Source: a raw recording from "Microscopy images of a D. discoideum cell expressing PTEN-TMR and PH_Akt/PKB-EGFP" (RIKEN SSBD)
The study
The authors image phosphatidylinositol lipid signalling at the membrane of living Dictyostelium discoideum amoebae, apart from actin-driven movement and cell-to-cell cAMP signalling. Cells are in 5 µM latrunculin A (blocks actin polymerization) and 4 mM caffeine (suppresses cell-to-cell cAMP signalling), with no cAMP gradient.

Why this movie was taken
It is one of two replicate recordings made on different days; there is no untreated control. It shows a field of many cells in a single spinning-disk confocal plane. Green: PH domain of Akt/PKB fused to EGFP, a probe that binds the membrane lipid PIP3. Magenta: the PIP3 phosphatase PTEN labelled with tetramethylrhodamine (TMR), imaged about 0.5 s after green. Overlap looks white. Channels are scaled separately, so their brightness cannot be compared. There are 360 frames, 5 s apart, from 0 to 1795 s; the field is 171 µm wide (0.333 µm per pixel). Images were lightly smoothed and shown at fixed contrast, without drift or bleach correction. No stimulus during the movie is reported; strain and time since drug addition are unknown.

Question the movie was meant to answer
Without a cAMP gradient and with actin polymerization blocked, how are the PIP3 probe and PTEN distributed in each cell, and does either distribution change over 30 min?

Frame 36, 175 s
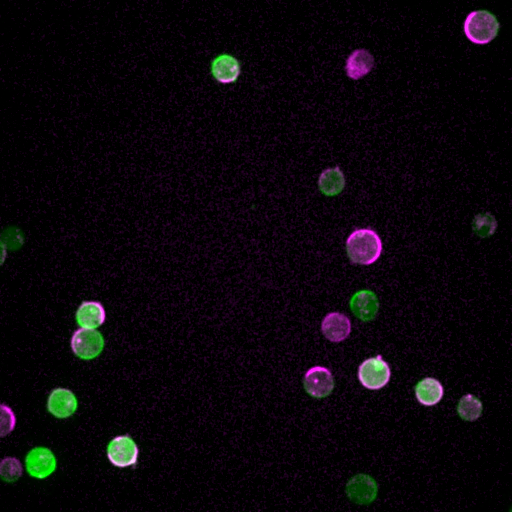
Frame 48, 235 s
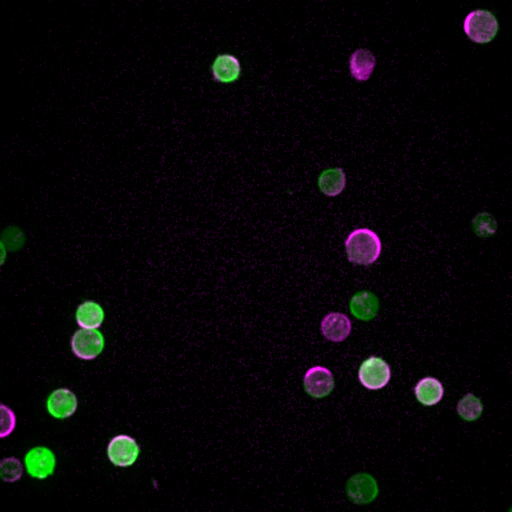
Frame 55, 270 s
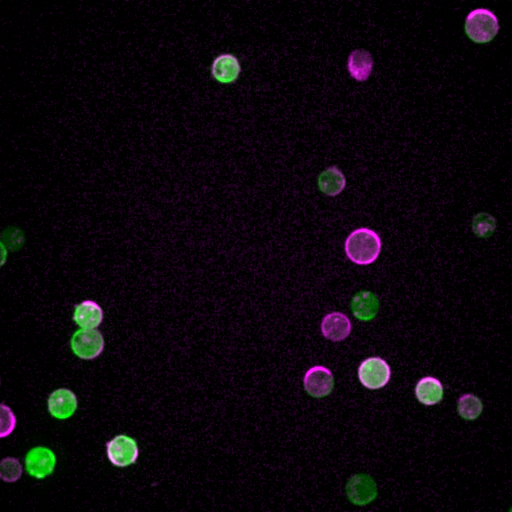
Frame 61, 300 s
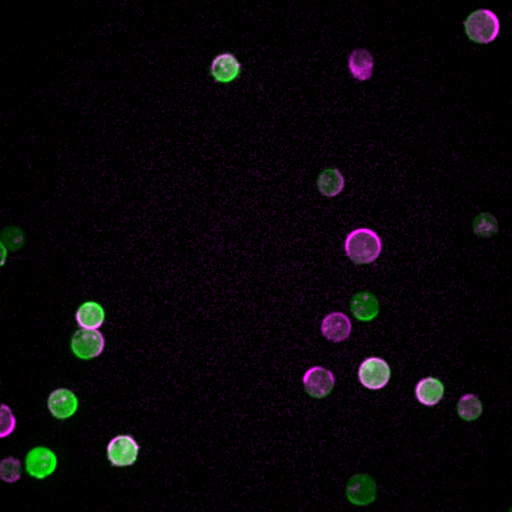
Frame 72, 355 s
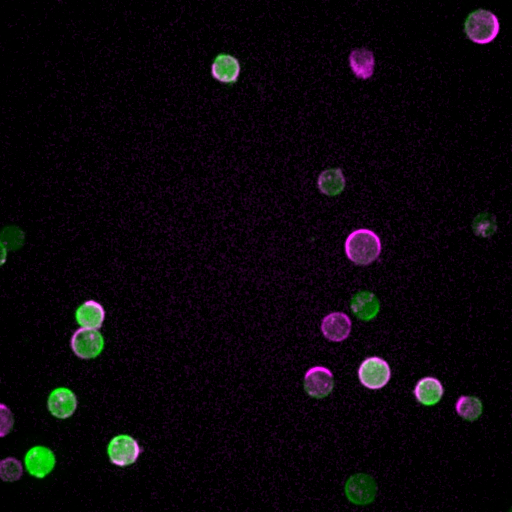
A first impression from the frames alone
Two different 'quiet' states: some cells collapse to a rim with little PTEN, others to a rim full of PTEN. Seen: when the smallest cell loses its crescent (about 175-235, 870-960, 1150, 1535 s) its rim keeps little PTEN-TMR and looks faintly PH-edged, with PTEN mostly inside. The lower-left cell looks similar for most of 615-1690 s. The PTEN-rimmed neighbour instead falls quiet with PTEN around its whole edge (about 825 and 1150 s). Established: PIP3 and PTEN tend to exclude each other. Inference: the circuit may have two uniform states, one activated or PTEN-released and one resting and PTEN-covered, with waves between them. The notes treated both as loss of polarity or low excitability. A crescent leaving the plane could mimic the first state.

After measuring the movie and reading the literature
Cell edge rests PTEN-poor or PTEN-covered
In drug-rounded amoebae the part of the cell edge seen in one optical slice sometimes becomes even all round, nearly free of the enzyme PTEN in 2 of 23 cells or coated with it in 10 of 23, and these looks resemble the two already-known states of the PIP3–PTEN switch.

The test that would settle this, imaging the whole surface of each cell, cannot be run on a single-plane movie. What follows concerns the visible edge only.

The contrast is real. In the lower-left cell at 825 s, PTEN on the edge is 0.60 of its cytosol and the PIP3 probe 1.53, nearly even all round. The smallest cell reaches 0.45–0.53 at three of six cited times; the other three keep a PTEN spot or patch. The PTEN-rimmed neighbour is opposite at 1150 s: PTEN 2.54, probe 0.47 (images 3, 14, 15, 27).

It is uncommon. A strictly flat PTEN-poor edge occurs in 2 of 23 cells, both in this movie, and a flat PTEN-covered edge in 10 of 23, in both movies. Quiet frames form two clusters, but two cells make the low one, and across cells the PTEN-covered share is a continuum. So the data show two looks of the visible edge, not two classes of cell. No cell shows both under the strict test.

Are these the two known membrane states? PTEN says yes: quiet edges match, or lie below, the corresponding sector during waves. The PIP3 probe says only partly: on PTEN-poor quiet edges it is lower than in the wave sector in 8 of 8 comparisons. Spreading one probe pool over more membrane could do this, but so could a weaker-PIP3 state. The PTEN-poor edge is still clearly richer in the probe than a PTEN-covered one.

The largest threat is geometry. A single slice could lose a crescent that moved above or below, and published work finds activity confined or pinned there. If PTEN left the whole membrane, the cytosol should brighten. It did in two spells of the lower-left cell, but not at that cell's largest loss, nor in the smallest cell. The test also failed in four wave cells, so it is undecided. Smoothing, clipping, black level and focus do not account for the reversals.

The cause is untested. Matsuoka and Ueda 2018, using the same probes and drugs, described the two exclusive states and drove the whole membrane between them by changing PI3K activity, close to the experiment the first reader proposed. A 2024 review describes cell-to-cell differences in domain activity. What remains new is narrow: an undisturbed cell spending minutes with an all-round PTEN-poor edge and then returning, resting mainly on one cell.

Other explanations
1. PTEN crescent leaves the focal plane: about 0.45 for c15, 0.6 for c18. For: a single plane; in c18 the rim loses 0.118 but cytosolic PTEN changes +0.002 ± 0.006 (6 events), where full release should give roughly +0.1 (my geometric estimate), and its crescent narrows from about 190° to 40° as it goes; c15's largest loss, near 575 s, shows +0.004 against +0.117 expected. Against, c15 only: cytosol +0.037 in 2 of 2 quiet spells, windowed r −0.34 (null −0.17 to 0.19), and the crescent fades within about 15–25 s at similar width. The test finds no coupling in 4 of 4 wave cells used as controls, and in the simple version is significant in only a minority of cells, so it decides nothing. 
2. A third, weaker-PIP3 state with PTEN released: about 0.2. For: lower PH in 8 of 8 comparisons. Against: PTEN level equals the wave PTEN-poor zone, and PH stays well above that of PTEN-covered rims. 
3. Focus drift: unlikely (0.05). Radius 15.75 and 15.82 px (c15), 12.81 and 12.79 (c18), quiet and other frames. 
4. Bleaching, clipping, black level: not the main cause. PTEN returns late; rim pixels at zero are 2% in quiet c15 and 10% in quiet c18, 5% otherwise in c18, so c18's lowest values may be slightly understated. 
5. One continuum: partly true. Occupied perimeter is continuous across cells, and a two-group fit is not preferred in 3 of 25 cells (c12a, o2a, o33); c10b, c14 and o2b are not clearly two-peaked either. 
6. Fixed cell types: undecided. 0 of 23 cells show both looks under the strict test, 3 of 23 under the loose one, 2–4 by perimeter share depending on threshold... 3, 4 and 3 at the three thresholds tried.

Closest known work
Nearest: PMC6203803 (opened; Matsuoka & Ueda 2018). Same probes and drugs; every local membrane position is PTEN-rich/PIP3-free or PIP3-rich/PTEN-free; diluting LY294002 expands the PIP3 region to the whole membrane. Differs: whole-membrane states were set by inhibitor dose or by mutants. Left as new: spontaneous, minutes-long all-round PTEN-poor rim with return, in 2 of 23 cells, in one plane. 
PMC10933043 (opened; 2024 review): two relatively stable states within waves, whole-membrane PTEN re-coverage after pseudopod retraction, cell-to-cell variation. 
PMC6432713 (opened; Fukushima 2019): bistable PIP3/PTEN network driven by excitable Ras; waves. 
PMC3199247 (opened): PTEN-occupied and PTEN-depleted states with sharp switches; substrate-attached membrane, recovery from actin loss. 
PMC8479871 and PMC11079865 (opened): in latrunculin-treated or simulated cells, activity can be confined or pinned to bottom or top, which supports the out-of-plane rival. 
PMC3446687 (Gerisch 2012): not available, not read.

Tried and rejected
Cytosol mass balance as proof of release or escape: inconsistent and failed its controls. Zone comparison with one shared PTEN cutoff: partly circular, replaced. Probe level or size as cause: not significant. Focus shift by radius: none. Black-level loss: small. Left out: c10b (static), o8 (bright attached body), o32 (tracking failed), very PTEN-dim cells.

